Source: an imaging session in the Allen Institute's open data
# Two VIP cells that burst at rest, in a population that wakes with movement

Inhibitory neurons that make vasoactive intestinal peptide (VIP) are known for switching on when a mouse runs. In this patch of primary visual cortex, 75 of 77 VIP cells were more active when the mouse moved. The other two, lying 99 µm apart and more than 200 µm deep, did the opposite. While the mouse sat still they produced huge calcium events every few seconds, often at the same moment. When it moved, these events became much rarer.

Yet these two cells treated visual stimuli much as their neighbours did. Strong gratings suppressed both kinds of cell, and both recovered sooner after a fast grating than after a slow one. In this mouse, VIP cells that disagreed about behaviour largely agreed about vision.

## The circuit and the experiment

Other work has shown that VIP cells mainly inhibit somatostatin (SST) interneurons, which in turn inhibit pyramidal cells. Active VIP cells can therefore take a brake off the cortex. SST cells also inhibit VIP cells, so the two groups compete. Locomotion favours the VIP side, partly through acetylcholine, while large, high-contrast patterns favour the SST side (see Millman and colleagues, eLife, 2020). Only VIP cells were recorded here, so every statement below about their partners is an inference.

The animal was a five-month-old male whose VIP cells carried the calcium indicator GCaMP6f. A two-photon microscope imaged eight planes, 52 to 290 µm deep and 400 µm across, about 11 times a second for an hour. The mouse had no task. It watched drifting gratings in eight directions, each shown for two seconds and followed by a one-second grey pause. Two blocks varied contrast from 5 to 80% at a drift rate of 1 Hz. Two others varied drift rate from 1 to 15 Hz at 80% contrast. A few trials were blank, and six minutes of grey screen divided the session in half.

The mouse was fully at rest for three quarters of the hour. It moved its wheel in 30 bouts that filled a tenth of the time, shuffling and walking at about 4 cm/s. The 77 cells are those with a clear cell body and clear activity, each counted once even if it appeared in two planes. Activity is given as the percentage by which fluorescence exceeded the cell's baseline. Population averages cover 74 cells, leaving out the two bursting cells and a third described with them.

## The bursting pair

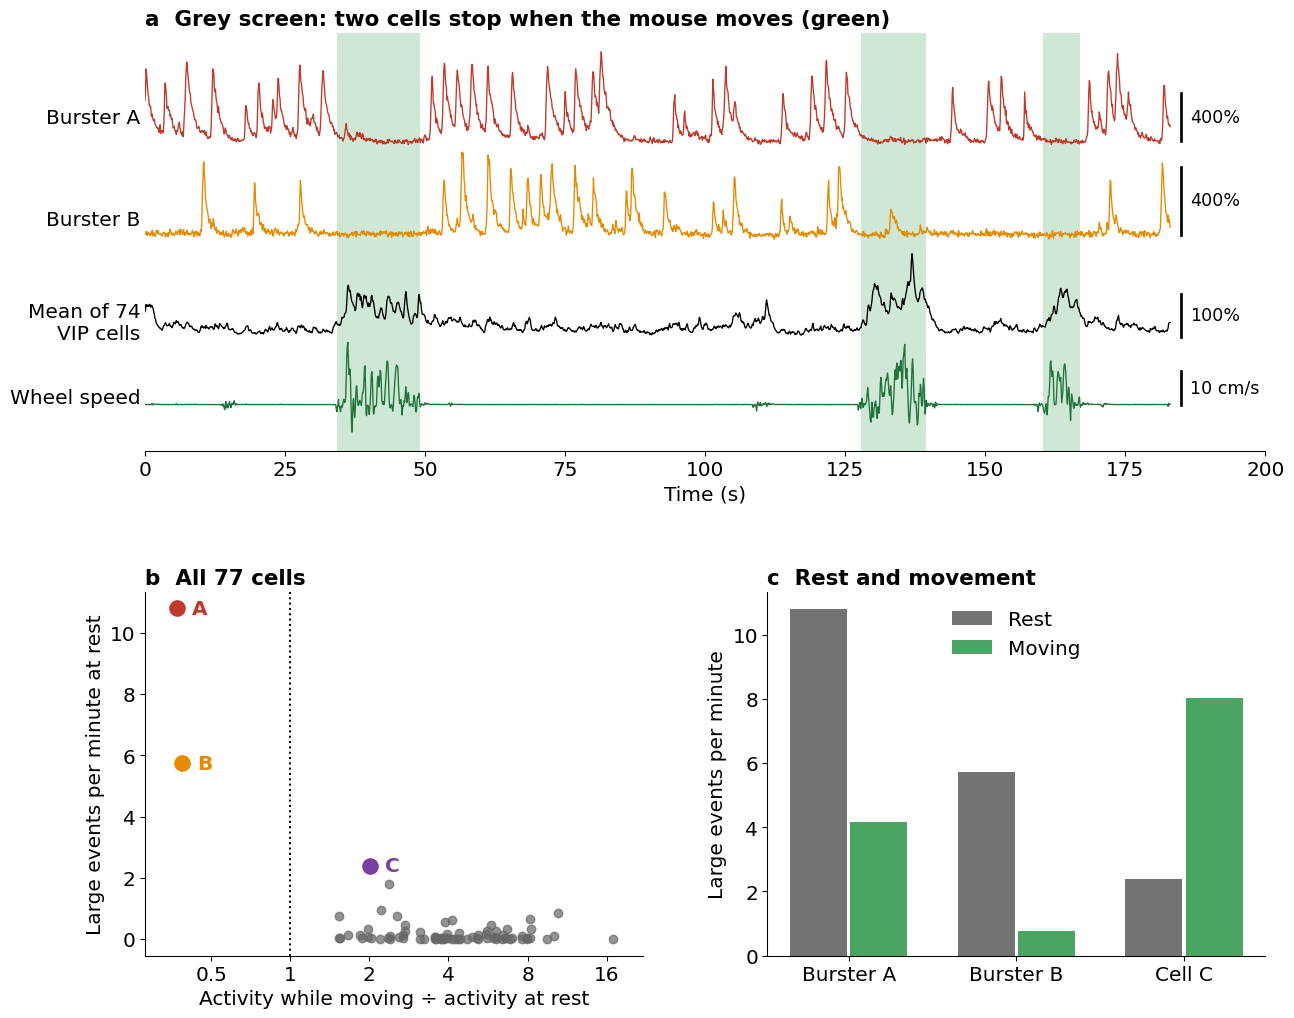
*Figure 1. (a) Three minutes of grey screen, with movement shaded green. (b) Two cells stand apart in both their event rate and their response to movement. (c) A third cell with large events does not share their preference for rest.*

**1. Two cells produced half of all large events at rest.** Call an event large if fluorescence climbs by at least 150% of baseline within 0.4 s. In a typical VIP cell such events were rare: the median cell had two in 47 minutes of rest, and 22 cells had none. The ordinary cells produced 58% of their large events during the tenth of the session spent moving.

Cell A, at 255 µm, had 614 large events in the hour. Cell B, at 220 µm, had 311. Together they accounted for 53% of all large events at rest. That share ranged from 28 to 69% with looser or stricter definitions of large, but the same two cells always led.

Their events had a consistent form. The median size was 410% of baseline in A and 280% in B, and size varied by only about a quarter from one event to the next. Each rose in under 0.3 s and fell by half in 0.4 to 0.5 s. The median interval was 3.7 s in A and 5.9 s in B, but the timing was irregular, and B once went more than two minutes without an event.

Events this large and quick most likely reflect bursts of spikes, so I call the two cells bursters, although no spikes were recorded. In brain slices, some layer 2/3 VIP cells fire bursts that depend on T-type calcium channels (work by Prönneke and colleagues, cited in Meng and colleagues, Journal of Neuroscience, 2023). Such a regenerative current could explain why each event ran to a similar size. Whether A and B are that kind of cell is a guess.

**2. Movement recruited the population and quietened the pair.** During movement the population rose from 14% to 62% above baseline, following the wheel by about 0.3 s. The median cell became four times as active, and the increase was individually reliable in 73 cells. The bursters dropped to less than 40% of their resting activity. A fell from 10.8 to 4.2 bursts per minute, and B from 5.7 to 0.8.

Much of the movement happened during strong gratings, which suppress VIP cells anyway, but that does not explain the drop. Had the bouts fallen at random within the same stimulus blocks, they would have contained about 61 bursts from A and 28 from B. They contained 27 and 5. On the grey screen neither cell gave a full burst in 60 s of movement, against resting rates of 15 and 5 per minute. Nor did the cells slip out of focus as the mouse walked, because their fluorescence between bursts stayed near its usual level.

One possible mechanism is that the bursters receive the same arousal signal as their neighbours and respond differently. Acetylcholine-like drugs depolarise VIP cells in slices (Goff and Goldberg, eLife, 2019), and steady depolarisation inactivates T-type channels. A cell could then lose its bursts while being excited. Against this, calcium between bursts did not rise during walking, as it should if steady firing had taken over. The simpler alternative is that the bursters are inhibited, perhaps by the other VIP cells.

There is a precedent for such cells. Bugeon and colleagues (Nature, 2022) found that one molecular type of VIP cell, marked by reelin, was more active at rest than during running. They provisionally linked that type to layer 1, however, and this pair lay much deeper. Large events alone also did not predict a preference for rest. Cell C, at 290 µm, had the third-highest resting rate, 2.4 per minute, and reached 8.0 during movement. It was just as active in the 15 s after a bout, so it seemed to follow restless spells more than movement itself. Lying at the edge of the field, it also slid partly out of view in late bouts.

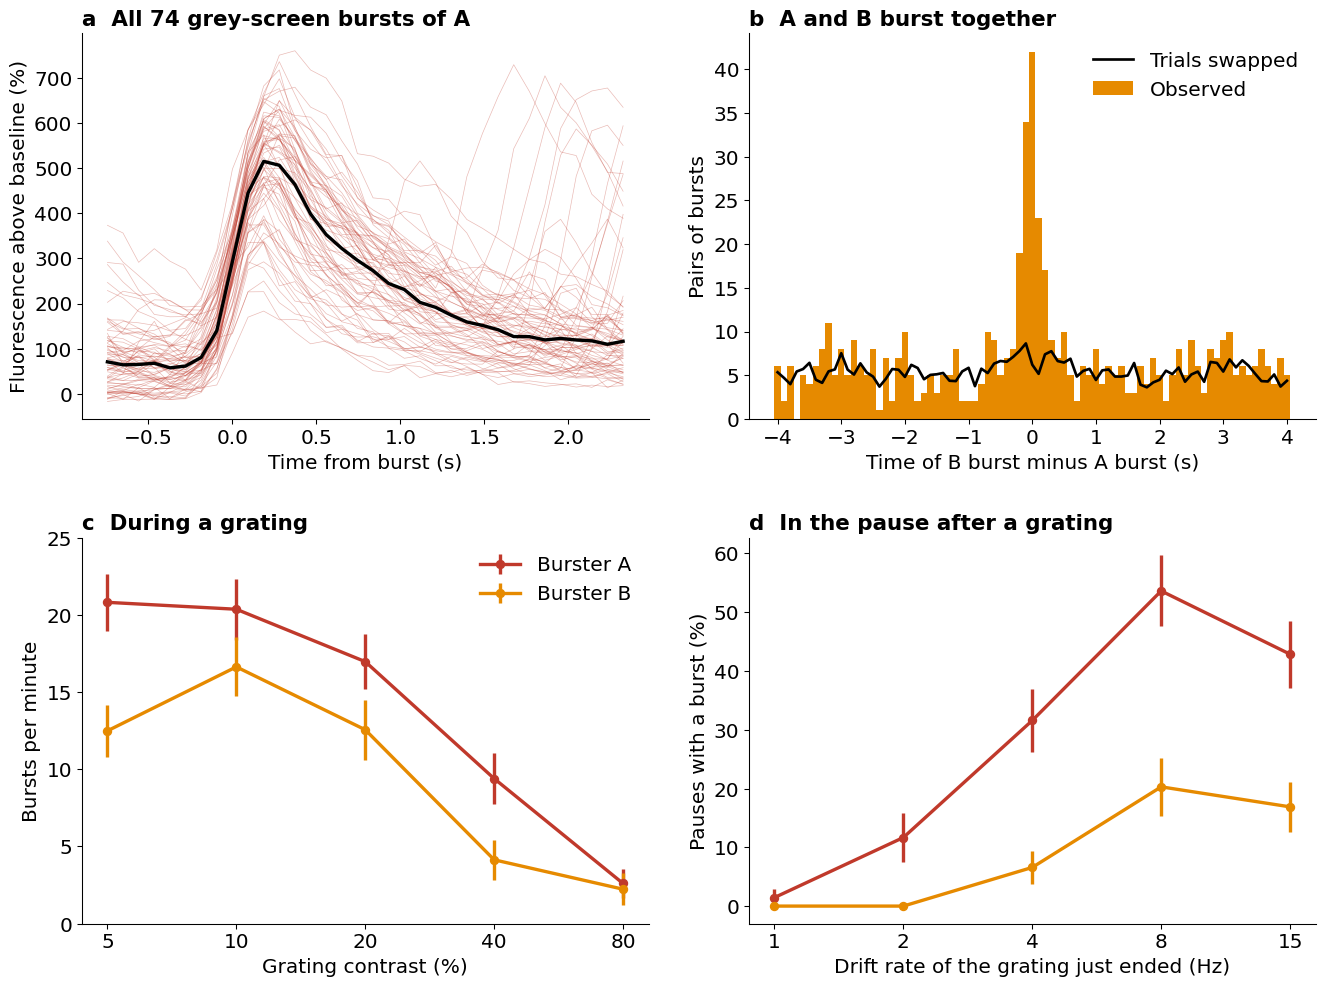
*Figure 2. (a) Single bursts and their median. (b) Coincident bursts far exceed what the shared stimulus predicts. (c, d) Bursting at rest, during and after gratings. Error bars are standard errors across trials.*

**3. The bursters often fired together.** During the grating blocks, 48% of B's bursts came within a quarter of a second of a burst in A. Shared stimuli and chance would give 13%, judging from other trials of the identical grating. Neither cell consistently led. The coupling persisted on the grey screen, where 8 of B's 24 bursts had a partner and about 3 were expected.

These were two separate neurons. Their cell bodies were distinct, and three quarters of A's bursts had no partner in B. The bursts were also not flashes of the whole tissue, since background fluorescence across the eight planes rose by only 2 to 9% when A burst.

The coupling extended beyond the pair. Cell C, 180 µm from A, shared 38% of its large events with A, again against 13% expected. For the median ordinary cell, only 15% of its biggest events at rest coincided with A's, though a few cells reached 30 to 40%. Yet most ordinary cells rose slightly when A burst, lifting the population about 4 percentage points more than the stimulus predicted. A common trigger, such as a brief wave of excitation or a lapse in inhibition, is the most economical explanation. Direct connections between the cells could contribute. If bursters contact the usual VIP targets, they would release pyramidal cells in brief, joint pulses during rest, when other VIP cells are only weakly active.

## What gratings do, and what they leave behind

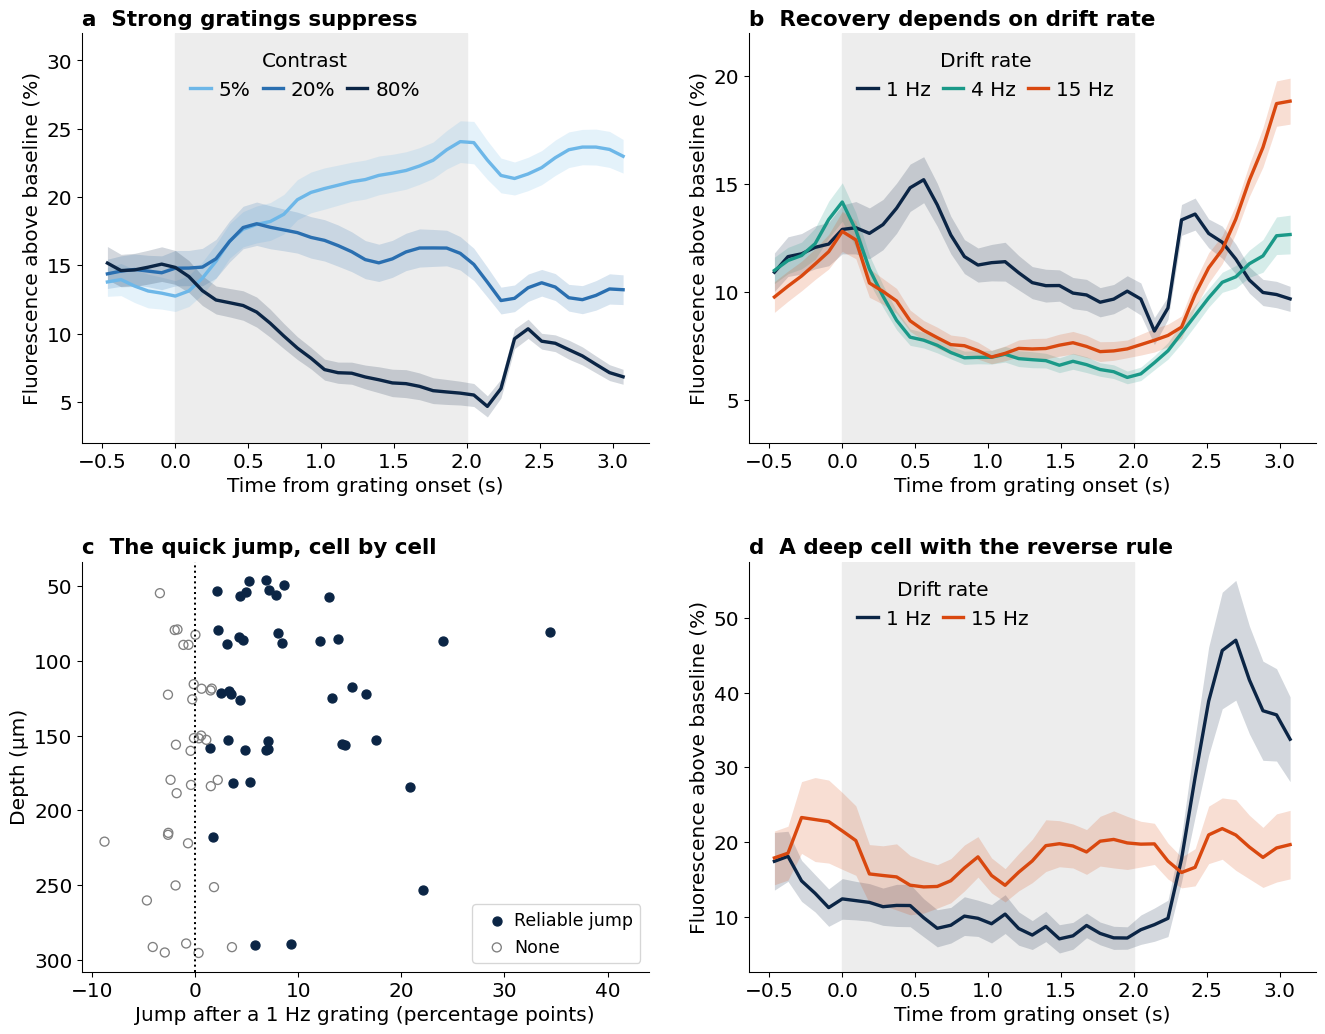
*Figure 3. The mouse is at rest throughout. Grey shading marks the grating, and coloured bands are standard errors. (a, b) Population averages. (c) The brief response to the end of a slow grating, by depth, with cells from each plane spread slightly. (d) A deep cell that answered the end of slow gratings but not fast ones.*

**4. Contrast suppressed ordinary cells and bursters alike.** At rest the population sat 21% above baseline during the faintest gratings, the same as on the few blank trials in those blocks. It fell to 16% at a contrast of 20%, and to 7% at the highest contrast. Sixty-two of the 77 cells were reliably less active at high contrast than at low, and only one was more active. From lowest to highest contrast, A fell from 21 to 2.6 bursts per minute and B from 13 to 2.2. When the long run of strong gratings gave way to the grey screen, resting activity in the population tripled, then sagged by about 40% over six minutes.

This suppression matches the findings of Millman and colleagues, who attributed it to SST cells recruited by high contrast. Their other main result, a strong preference for faint front-to-back motion, was not evident here. The population reached 22% for faint gratings moving roughly front to back and 20% for the reverse, a difference within chance, although some individual cells did vary with direction. The earlier study found the preference weak in stationary mice, and this mouse moved through only nine faint gratings.

Almost no cell ignored the screen. Contrast or drift rate reliably affected 76 of the 77.

**5. The cells recovered sooner after fast gratings.** Gratings drifting at 2 to 15 Hz all held the resting population at a similar low level, 6 to 8% above baseline. The difference between them appeared once they had gone. Over the one-second pause, activity climbed by 4 percentage points after a 2 Hz grating, 6 after 4 Hz, 8 after 8 Hz and 11 after 15 Hz. After a 1 Hz grating, which had held it at 11%, it ended the pause almost where it began.

The same ordering appeared in both halves of the session and on trials with a motionless wheel. Fifty-eight cells recovered reliably more after fast gratings than after slow ones, and three did the reverse. The bursters showed the effect most starkly. Cell A burst in 1% of the pauses after 1 Hz, 54% after 8 Hz and 43% after 15 Hz. For B the figures were zero, 20% and 17%. The screen was the same grey in every case, so for at least a second these cells carried a trace of how fast the vanished pattern had moved.

VIP cells are known to ramp up when an expected image is omitted (Garrett and colleagues, eLife, 2020), which suggests anticipation. But the pause here always lasted one second, so a timing signal alone would not depend on the previous drift rate. Nor did the population overshoot as a strong rebound would. Even after 15 Hz it reached only 18%, short of the 27% it averaged at rest on the long grey screen, and on the few occasions when the next trial was blank it went on rising to about 30%.

The population's climb therefore looks like a return towards the level that VIP cells hold when nothing suppresses them. The bursters, however, did overshoot. After 8 Hz they were about twice as likely to burst as in a resting second of the long grey screen, so rebound from inhibition may contribute in them. My guess is that slow gratings leave something behind that delays recovery. A slow pattern dwells on each patch of retina long enough to leave an afterimage, which could keep the suppressing circuit engaged. A fast pattern averages out to grey.

**6. The end of a slow grating drew a brief answer, mostly from shallow cells.** Although a strong 1 Hz grating was followed by little lasting recovery, its disappearance set off a quick jump in 42 of the 77 cells. The jump reached half its height in 0.28 s, peaked at 0.4 s and then faded. Its median size in those cells was 7 percentage points, and the largest was 34. It was about a third as big after 15 Hz gratings, and faint gratings ended with a small dip instead.

The jump was a stable trait of each cell: its size in the first half of the session predicted its size in the second, with a correlation of 0.92. It occurred in 35 of the 53 cells at 155 µm or shallower and in 7 of the 24 deeper cells. Its timing suggests a volley of visual excitation caused by the pattern vanishing. That would fit the afterimage idea, in which the end of a slow grating is itself a visual event.

Two deep cells, at 255 and 290 µm, formed a further exception. Contrast barely affected them while a grating was on, but when a strong 1 Hz grating ended in the contrast blocks they rose by 50 points or so and stayed high through the pause. Movement raised their activity eight- to tenfold. In the drift-rate blocks the shallower one rose by 28 points after 1 Hz and not at all after 15 Hz. It thus mirrored the bursters, preferring movement and the aftermath of slow patterns. The deeper one leaned the same way, 23 points against 6, but too erratically to establish a preference.

## When movement and vision compete

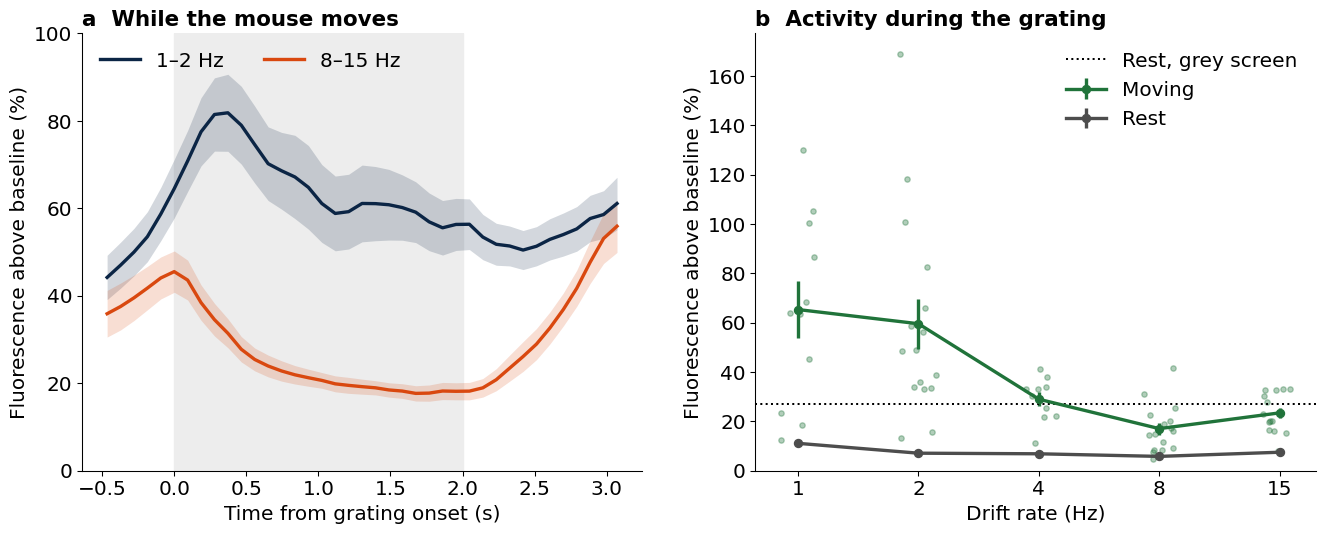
*Figure 4. (a) Population activity around strong gratings while the mouse moved. (b) Activity during the grating at each drift rate. Small dots are single trials with movement.*

**7. Fast gratings removed most of the activity that movement brought.** At rest, slow and fast strong gratings left the population at similar levels, 9% and 7% above baseline. Movement exposed a wide gap. The population averaged 62% during gratings at 1 to 2 Hz (27 trials) but only 20% at 8 to 15 Hz (30 trials). VIP cells in a moving mouse facing a fast grating were no more active than in a resting mouse facing a grey screen. Once the fast grating ended, they regained their earlier level within a second.

The difference was reliable in 63 cells, and it held in 11 of the 12 bouts that contained both kinds of grating. Wheel speed did not account for it. Among slow shuffles the two levels were 68% and 18%, and among faster walks they were 58% and 23%. Activity happened to be somewhat higher before the slow gratings, but the effect survived allowing for that. Nearly all these trials came from the last ten minutes of the session, so this finding has a narrower base than the others.

Fast gratings probably recruit more inhibition onto VIP cells than slow ones do, or supply less excitation. At rest the cells are already close to silent under any strong grating, which would hide the difference. Movement still tripled their activity under fast gratings, so its signal was arriving. How much disinhibition that signal can deliver seems to depend heavily on what the animal is seeing.

## How far this goes

This is one hour in one mouse, and the bursters are two cells. They show that such behaviour exists among VIP-labelled neurons, but not how common it is. Both were bright and lacked an obvious dark nucleus, so an effect of the indicator on their physiology cannot be excluded. Their orderly responses to contrast and movement, and their bursting throughout the hour, argue against dying cells.

The focal plane drifted slowly, and 53 of the 77 cells changed in baseline brightness by more than twofold. Comparisons between interleaved trials are largely protected from this, and the steadier cells showed the same effects of contrast and drift rate. Fluorescence percentages allow for an estimated dark signal and would be nearly halved without it. Completely silent cells would have been missed. Pupil size was not available, so movement stands in for arousal, and rest may include both drowsy and alert periods. Electrical recordings from deep VIP cells in an awake mouse would show whether movement stops the bursts by inhibiting these cells or by depolarising them.

